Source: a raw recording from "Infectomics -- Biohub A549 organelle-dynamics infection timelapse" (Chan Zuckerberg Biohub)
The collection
Live A549 human lung adenocarcinoma cells carrying fluorescent reporters are filmed in 3D over time on Mantis, a combined label-free and light-sheet microscope, to follow organelles with and without virus. With this marker there are 45 dengue fields and 9 uninfected control fields. Fields of one well can overlap, so they are not independent replicates.
This movie: dengue virus at MOI 5, one field, 67 frames 30 min apart, from 4 h to 37 h after infection (taking the archive's hours post perturbation as the first frame). Left, fluorescence: green is TOMM20 (mitochondria), magenta is pAL40, a viral infection reporter. The record does not describe pAL40's design; from general knowledge, flavivirus sensors of this kind are anchored in the endoplasmic reticulum and released to enter the nucleus when cut by the viral protease. Right, label-free phase of the same field, one plane. Scale 0.227 µm per pixel. Fluorescence is a projection that may not span the whole cell depth, shown with gamma 0.7 and fixed contrast; the brightest parts can saturate. Bleaching, drift and focus are not corrected. The field was not chosen for what it shows and may be uneventful.

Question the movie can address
Do reporter brightness and location, mitochondrial arrangement, and cell shape, number or survival change over the recording, and if so when and in which cells?

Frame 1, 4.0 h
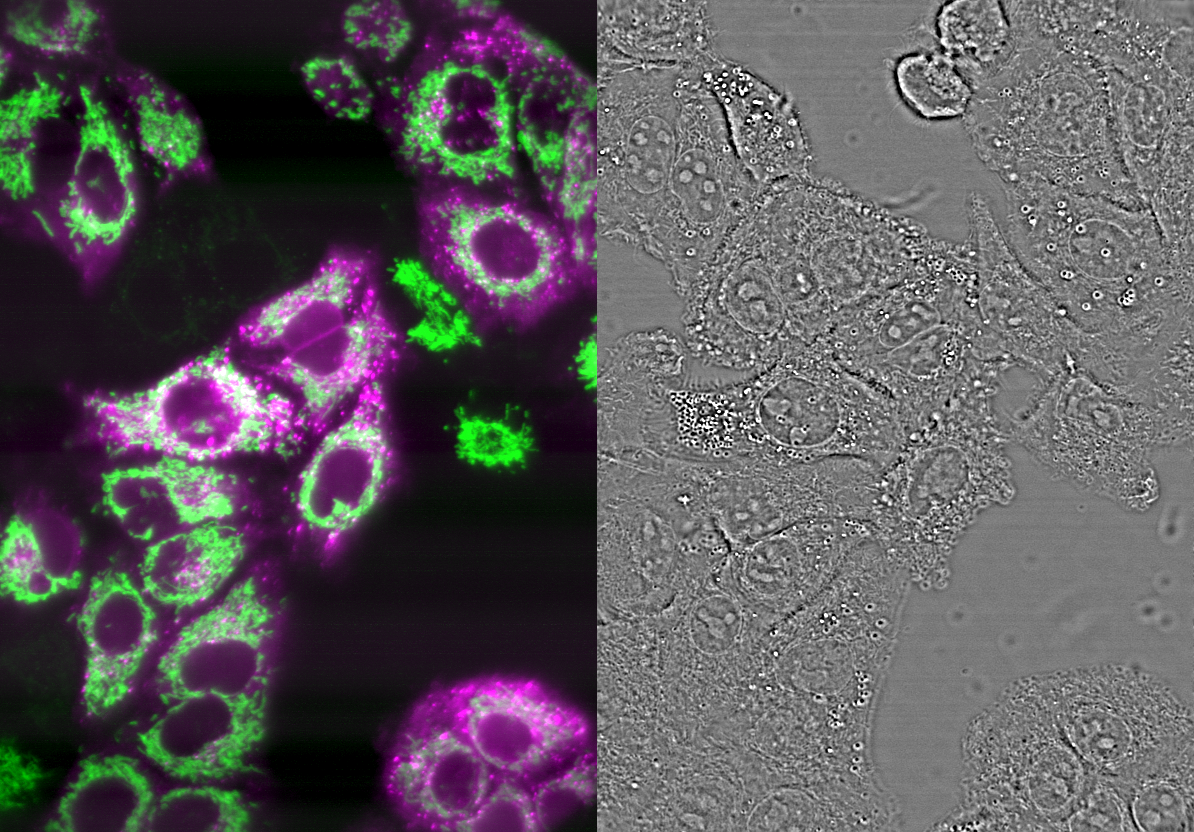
These A549 lung epithelial cells carry two reporters: TOMM20, an outer-membrane import receptor that outlines mitochondria, and pAL40, which reports infection. Dengue enters by endocytosis, and its RNA is translated and replicated on remodelled endoplasmic reticulum, where the viral NS2B-NS3 protease cuts the polyprotein. If pAL40 is an ER-anchored protease sensor, as in similar designs, cleavage should send it into the nucleus. The movie can therefore ask when each cell's viral protease becomes active, and whether its mitochondria, shape or survival change around that time.

At 4 h the cells look largely healthy: most are spread in contact with neighbours, with intact nuclei and prominent nucleoli in phase, and their mitochondria form dense threads and short rods around the nucleus. Two cells at the top are rounded, either in mitosis or poorly attached. pAL40 expression varies widely, and a few TOMM20-bright cells show almost none, so those cells may be unable to report infection. In expressing cells it fills the cytoplasm, with bright puncta, but a diffuse signal already lies over many nuclei. This early, that is probably baseline leakage or out-of-focus cytoplasm rather than cleavage, so a rise in the nucleus relative to the cytoplasm will be more informative than nuclear signal alone.

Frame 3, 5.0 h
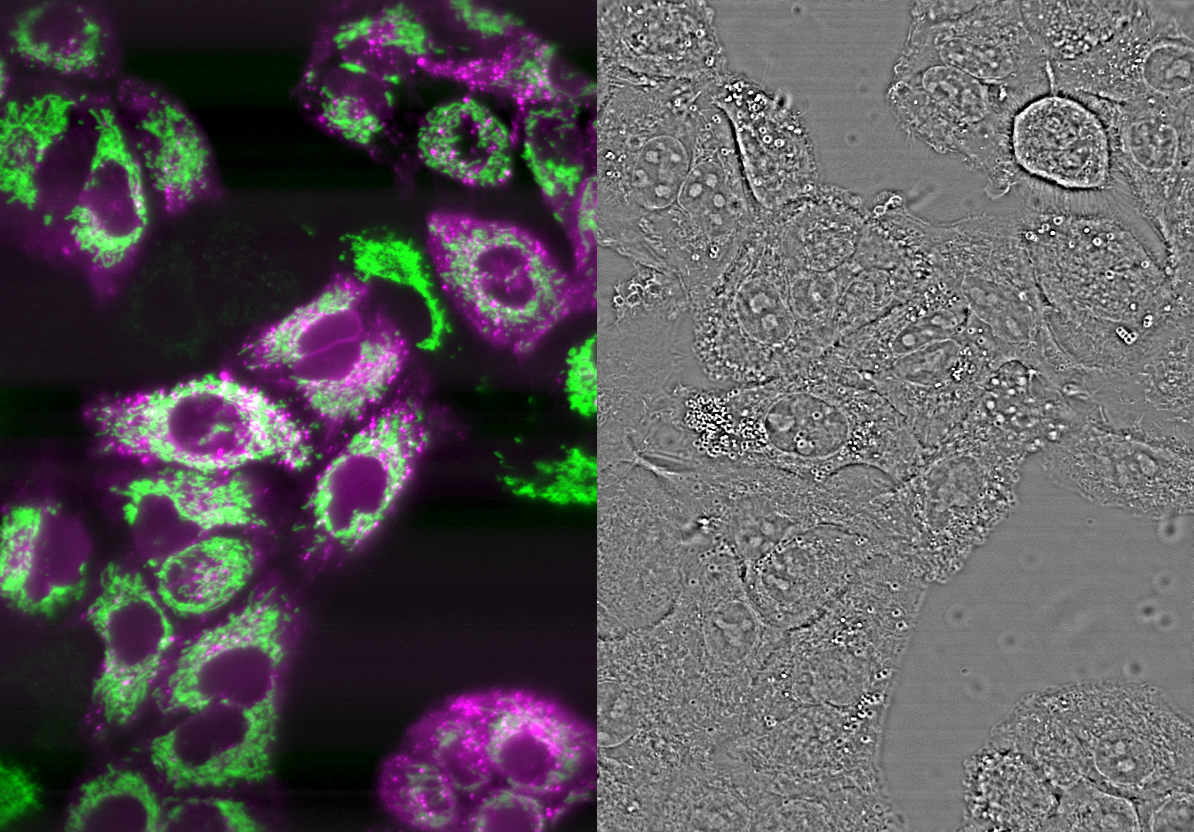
The uninterrupted cell cycle is the main activity so far, with no clear sign of viral protease switching on. The two rounded cells at the top flatten within 30 min and are spread side by side with visible nuclei by 5 h, which makes them probably daughters finishing division rather than poorly attached cells. Their large neighbour, still spread at 4.5 h, has now rounded up with a bright phase edge and fine retraction fibres. Its mitochondria have shortened and gathered around the centre, and no distinct nucleoli remain visible, so it is probably entering mitosis, although division is still needed to exclude rounding from stress. Two others round at 4.5 h: one in the almost reporter-free central patch, flat again by 5.0 h, and one in the pAL40-rich cluster beyond the gap, whose reporter surrounds a dark centre, probably condensed chromosomes.

The pAL40-poor, TOMM20-bright cells change shape and migrate, carrying intact threads of mitochondria. Elsewhere pAL40 shows no consistent shift into nuclei. It also marks a persistent line between two closely apposed nuclei, probably nuclear envelope or ER between them, which fits membrane anchoring but does not prove it.

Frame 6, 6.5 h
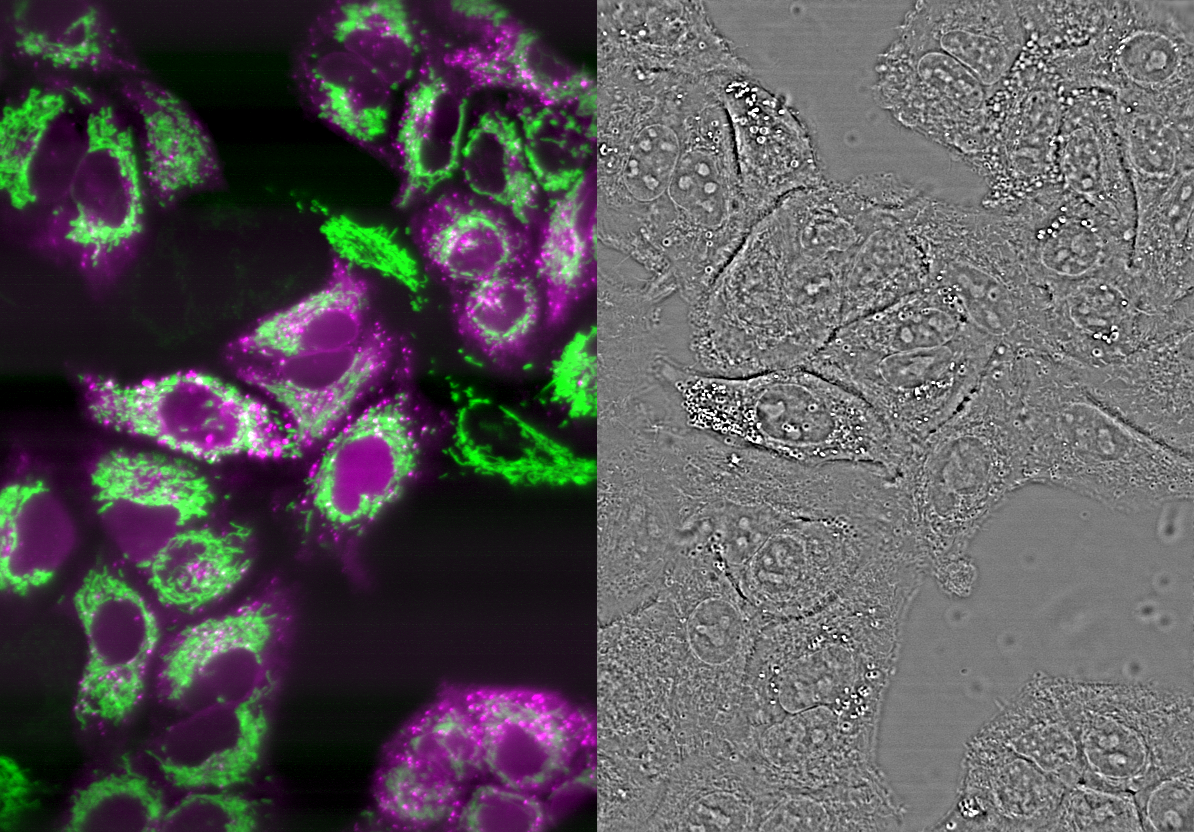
Two cells divide in this interval, so the cycle is still running about 6 h into infection. The rounded cell noted earlier has cleaved into two lobes joined by a narrow bridge at 5.5 h, confirming mitosis rather than stress. Its pAL40-rich neighbour, spread at 5.0 h, is also two rounded daughters by 5.5 h. Both pairs inherit mitochondria, and as they flatten by 6.5 h the organelles wrap around the re-formed nuclei, becoming threads most clearly in the first pair.

One undivided cell beside the open gap now gives the first candidate for protease activation: pAL40 brightens evenly in its nucleus at each step from 5.0 to 6.5 h, while the paired nuclei next to it stay much the same. Cleaved reporter entering the nucleus would explain this, although a change in focus or nuclear shape could contribute. Its cytoplasmic puncta persist and its mitochondria remain a perinuclear network, so any cleavage comes without obvious mitochondrial damage.

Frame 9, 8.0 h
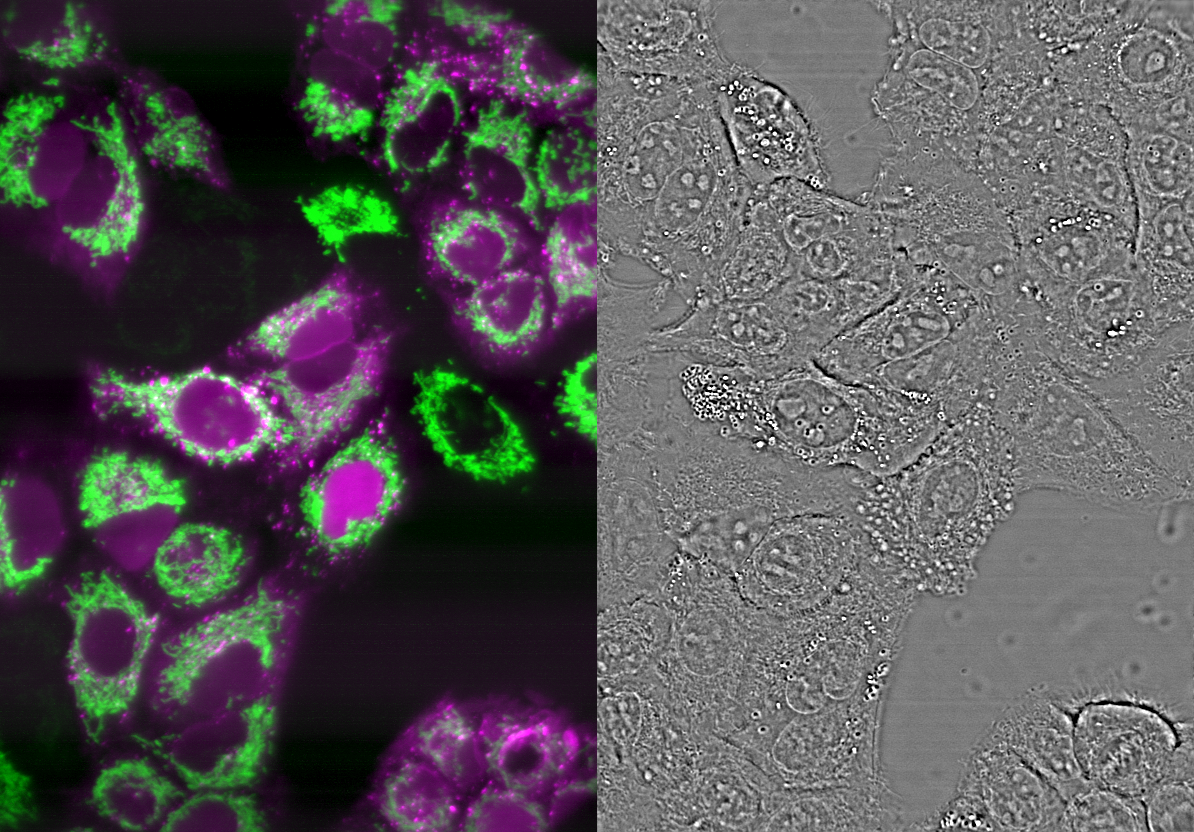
The candidate cell beside the open gap now makes a stronger case for viral protease activity. pAL40 in its nucleus has brightened at every step from 5.0 to 8.0 h, roughly threefold in all, while the two apposed nuclei next to it change far less. A steady climb over 3 h argues against a passing focus shift and fits continuing cleavage and nuclear import, although the cut itself is not visible. Other cells are starting more weakly: one nucleus of the upper-left pair and the nucleus of the cell to the left of the granule-filled one creep upward over the same 3 h. The asynchrony probably reflects when each cell's infection took hold. In the candidate, cytoplasmic puncta persist, so much of the reporter probably remains uncleaved or sequestered, and the mitochondria stay a dense perinuclear network.

Neighbouring cells keep cycling. In the central patch, where both reporters are nearly absent, several cells round up by 7.0 h and are flat again by 8.0 h with small nuclei, probably daughters of recent divisions. In the pAL40-rich cluster beyond the gap, a cell has rounded by 8.0 h and its pAL40 now surrounds a dark centre, probably condensed chromosomes excluding the reporter.

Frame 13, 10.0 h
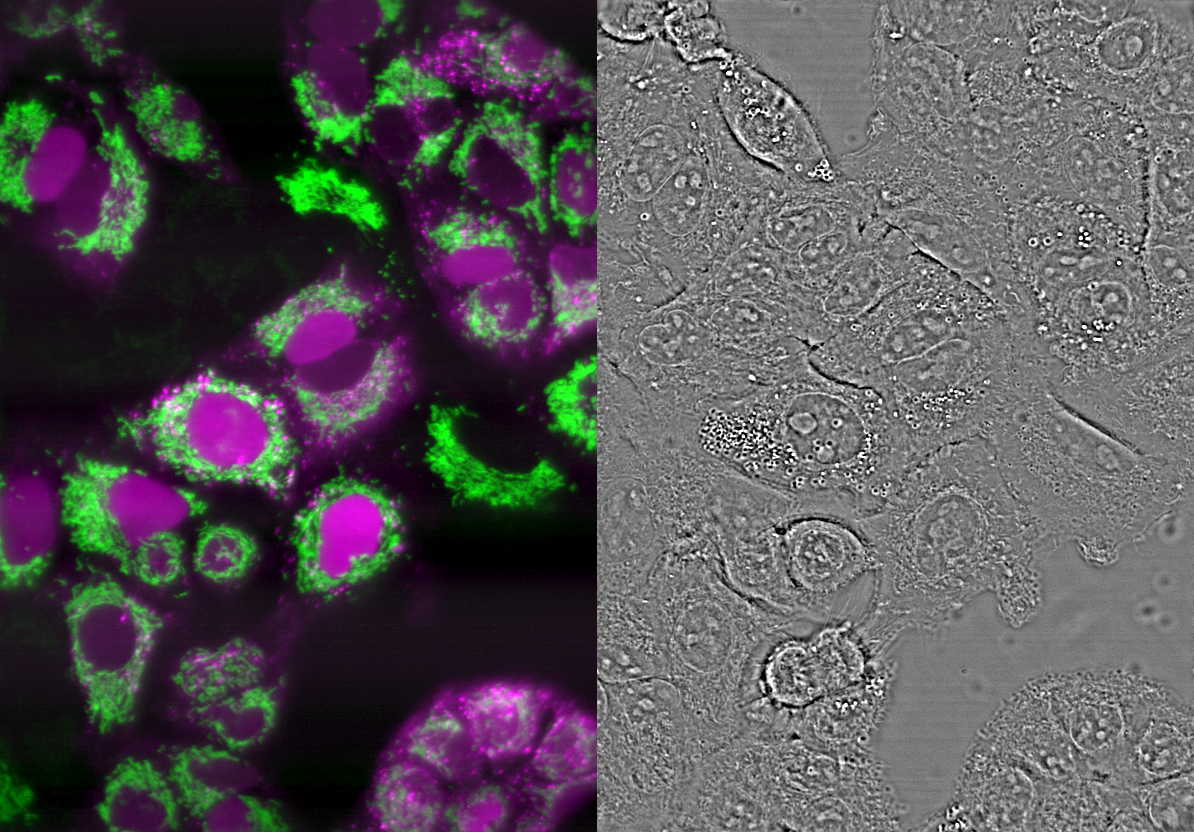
Viral protease activity now appears to be spreading from one cell to several, as expected if infections seeded together reach detectable protease levels at different times. pAL40 brightens progressively in the nucleus of the large, granule-filled cell, in its neighbour to the left, and in one member of each of three apposed nuclear pairs. The first candidate still climbs, by only about 15% between 8.0 and 10.0 h after its threefold rise before, as if its pool of uncut reporter were running down or import were approaching balance.

Within the pairs, one nucleus brightens while its partner stays dim. Cleaved reporter should reach both nuclei of a shared cytoplasm, so these are probably separate cells, and a field-wide intensity change is ruled out. Mitochondria in the brightening cells remain perinuclear networks with no obvious collapse.

Cells with little nuclear pAL40 keep dividing: one beside the left reporter-positive cell rounds by 9.0 h and cleaves by 9.5 h, giving two daughters with small mitochondrial rings. Another below it is rounded and bilobed at 10.0 h, probably dividing too.

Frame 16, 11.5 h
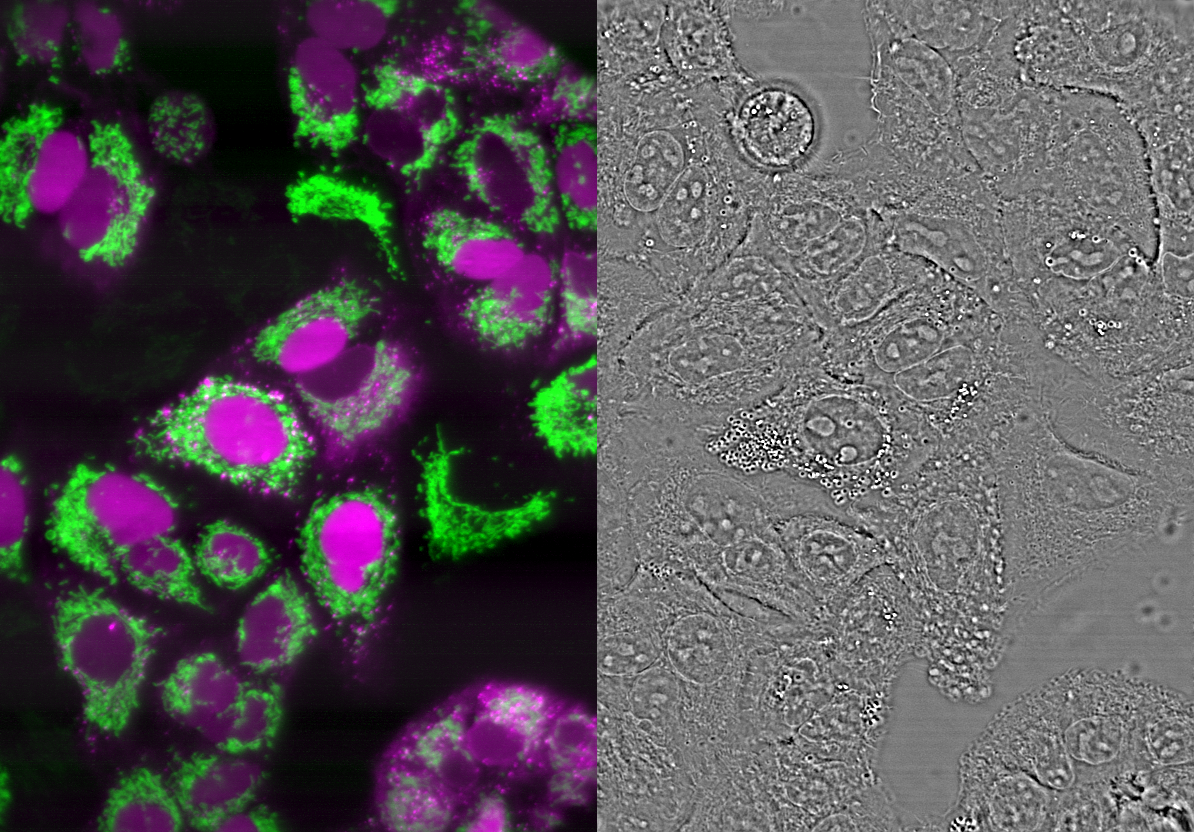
Protease activity now seems to reach some of the lagging partners. In the upper-left pair and the right-hand pair, pAL40 rises in the second, formerly dim nucleus over this interval, while the central pair's dim partner barely changes. This fits separate infections reaching detectable protease levels at different times, though slow sharing through a residual bridge is possible. The first candidate's near-saturated nucleus keeps a notch that mitochondria press into. That notch was already there at 4 h, before any rise in nuclear pAL40, so it is more likely this cell's own nuclear shape than an effect of viral membranes.

The bilobed cell had separated by 10.5 h, confirming division. Its daughters, and those born at 9.5 h, spread and fill their nuclei moderately with pAL40. Ordinary nuclear reassembly could trap diffuse reporter, so this is weak evidence for cleavage.

The granular, spindle-shaped cell at the upper gap rounds between 11.0 and 11.5 h, its mitochondria dispersing as short fragments. Mitosis is likely, but early death remains possible. Mitochondria in strongly reporter-positive cells remain networked.

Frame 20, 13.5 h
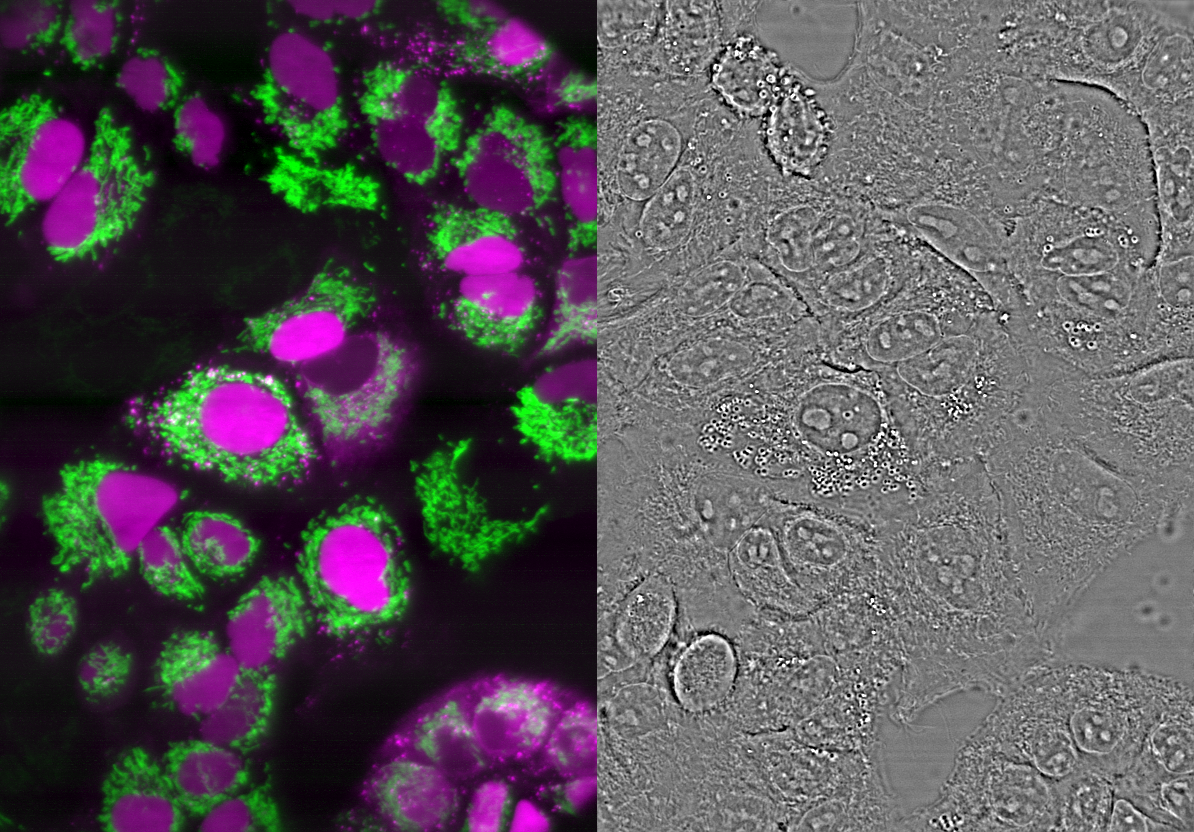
Infection and the cell cycle are still running side by side. Nuclear pAL40, the presumed readout of viral protease, continues to rise in the formerly dim partners of the upper-left and right-hand pairs, nearly matching their brighter neighbours by 13.5 h, and a cell near the upper-right edge also brightens. Two strongly filled nuclei come into view at the lower edge of the pAL40-rich cluster by 13.0 h, while the nuclei above them stay dark. The central pair's dim nucleus stays dim, which further supports two separate cells with different infection states.

The rounded cell at the upper gap has cleaved by 12.0 h, so mitosis, not death, explains its rounding. pAL40 then fills both daughter nuclei over 1.5 h, which could reflect cleavage or ordinary nuclear reassembly. At the left, another cell rounds by 13.0 h and is two compact cells by 13.5 h, with mitochondria in each.

The first candidate pulls in its granular tail at 11.5 to 12.0 h and keeps a perinuclear mitochondrial network. Its left reporter-positive neighbour's nucleus becomes wedge-shaped, probably through crowding or cytoskeletal tension. No strongly reporter-positive cell has visibly died.

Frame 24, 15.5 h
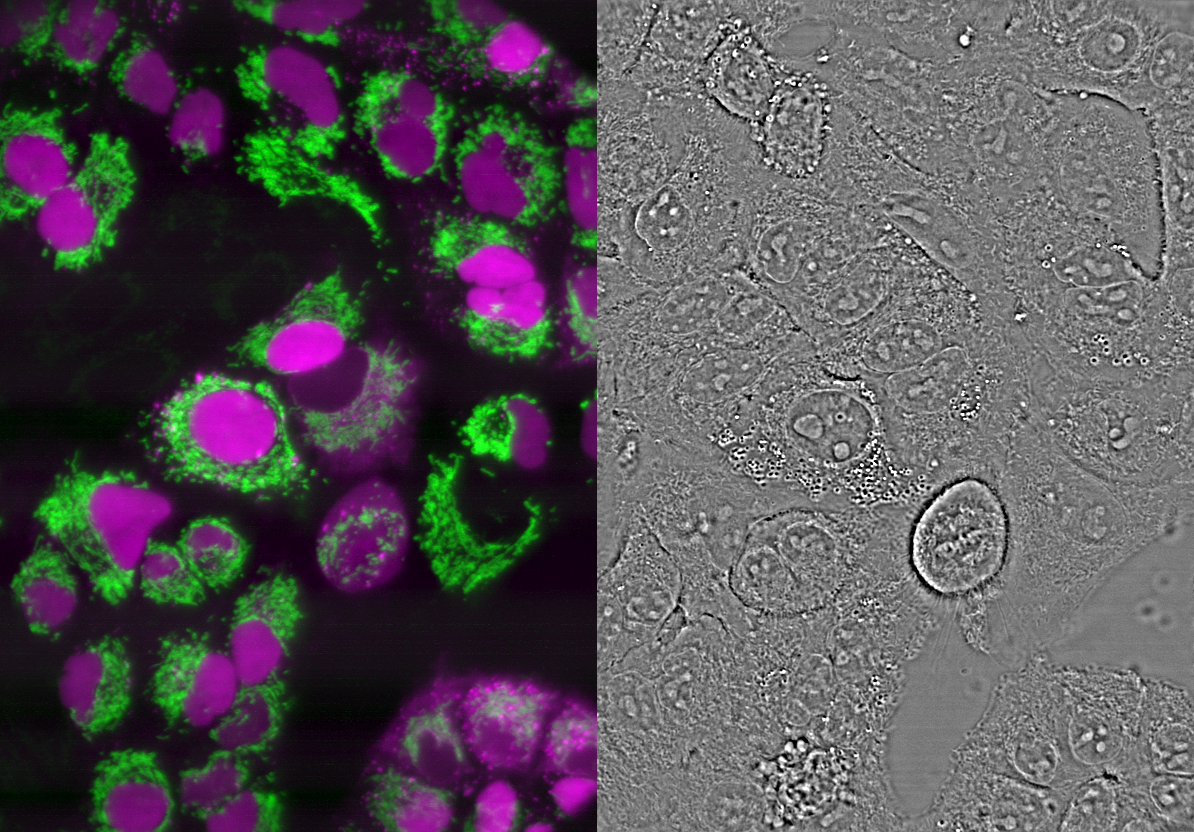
Strong reporter activation does not stop a cell from trying to divide. The first candidate, whose nucleus was filled with pAL40 until 15.0 h, rounds up within 30 min. Its pAL40 now spreads through the whole cell, its mitochondria scatter as short fragments, and phase shows a central band, probably condensed chromosomes. Nuclear envelope breakdown best explains this: nuclear pAL40 is released and diluted, as expected of soluble reporter rather than chromatin-bound or membrane-anchored protein. The drop therefore does not mean protease activity has ended, and division is still to be seen.

At the right edge, a pAL40-poor cell becomes two rounded daughters by 14.5 h, and nuclear signal returns as one flattens, probably through ordinary reassembly. The right-hand pair's lower nucleus grows lobed, with mitochondria in its cleft.

The first death of the recording begins near the bottom. A small spread cell with moderate nuclear pAL40 is intact at 15.0 h and blebs in phase at 15.5 h, while its TOMM20 still shows threaded mitochondria and its nucleus still holds pAL40. Apoptosis is likely, beginning before any visible mitochondrial breakdown; infection is a possible cause, not a shown one.

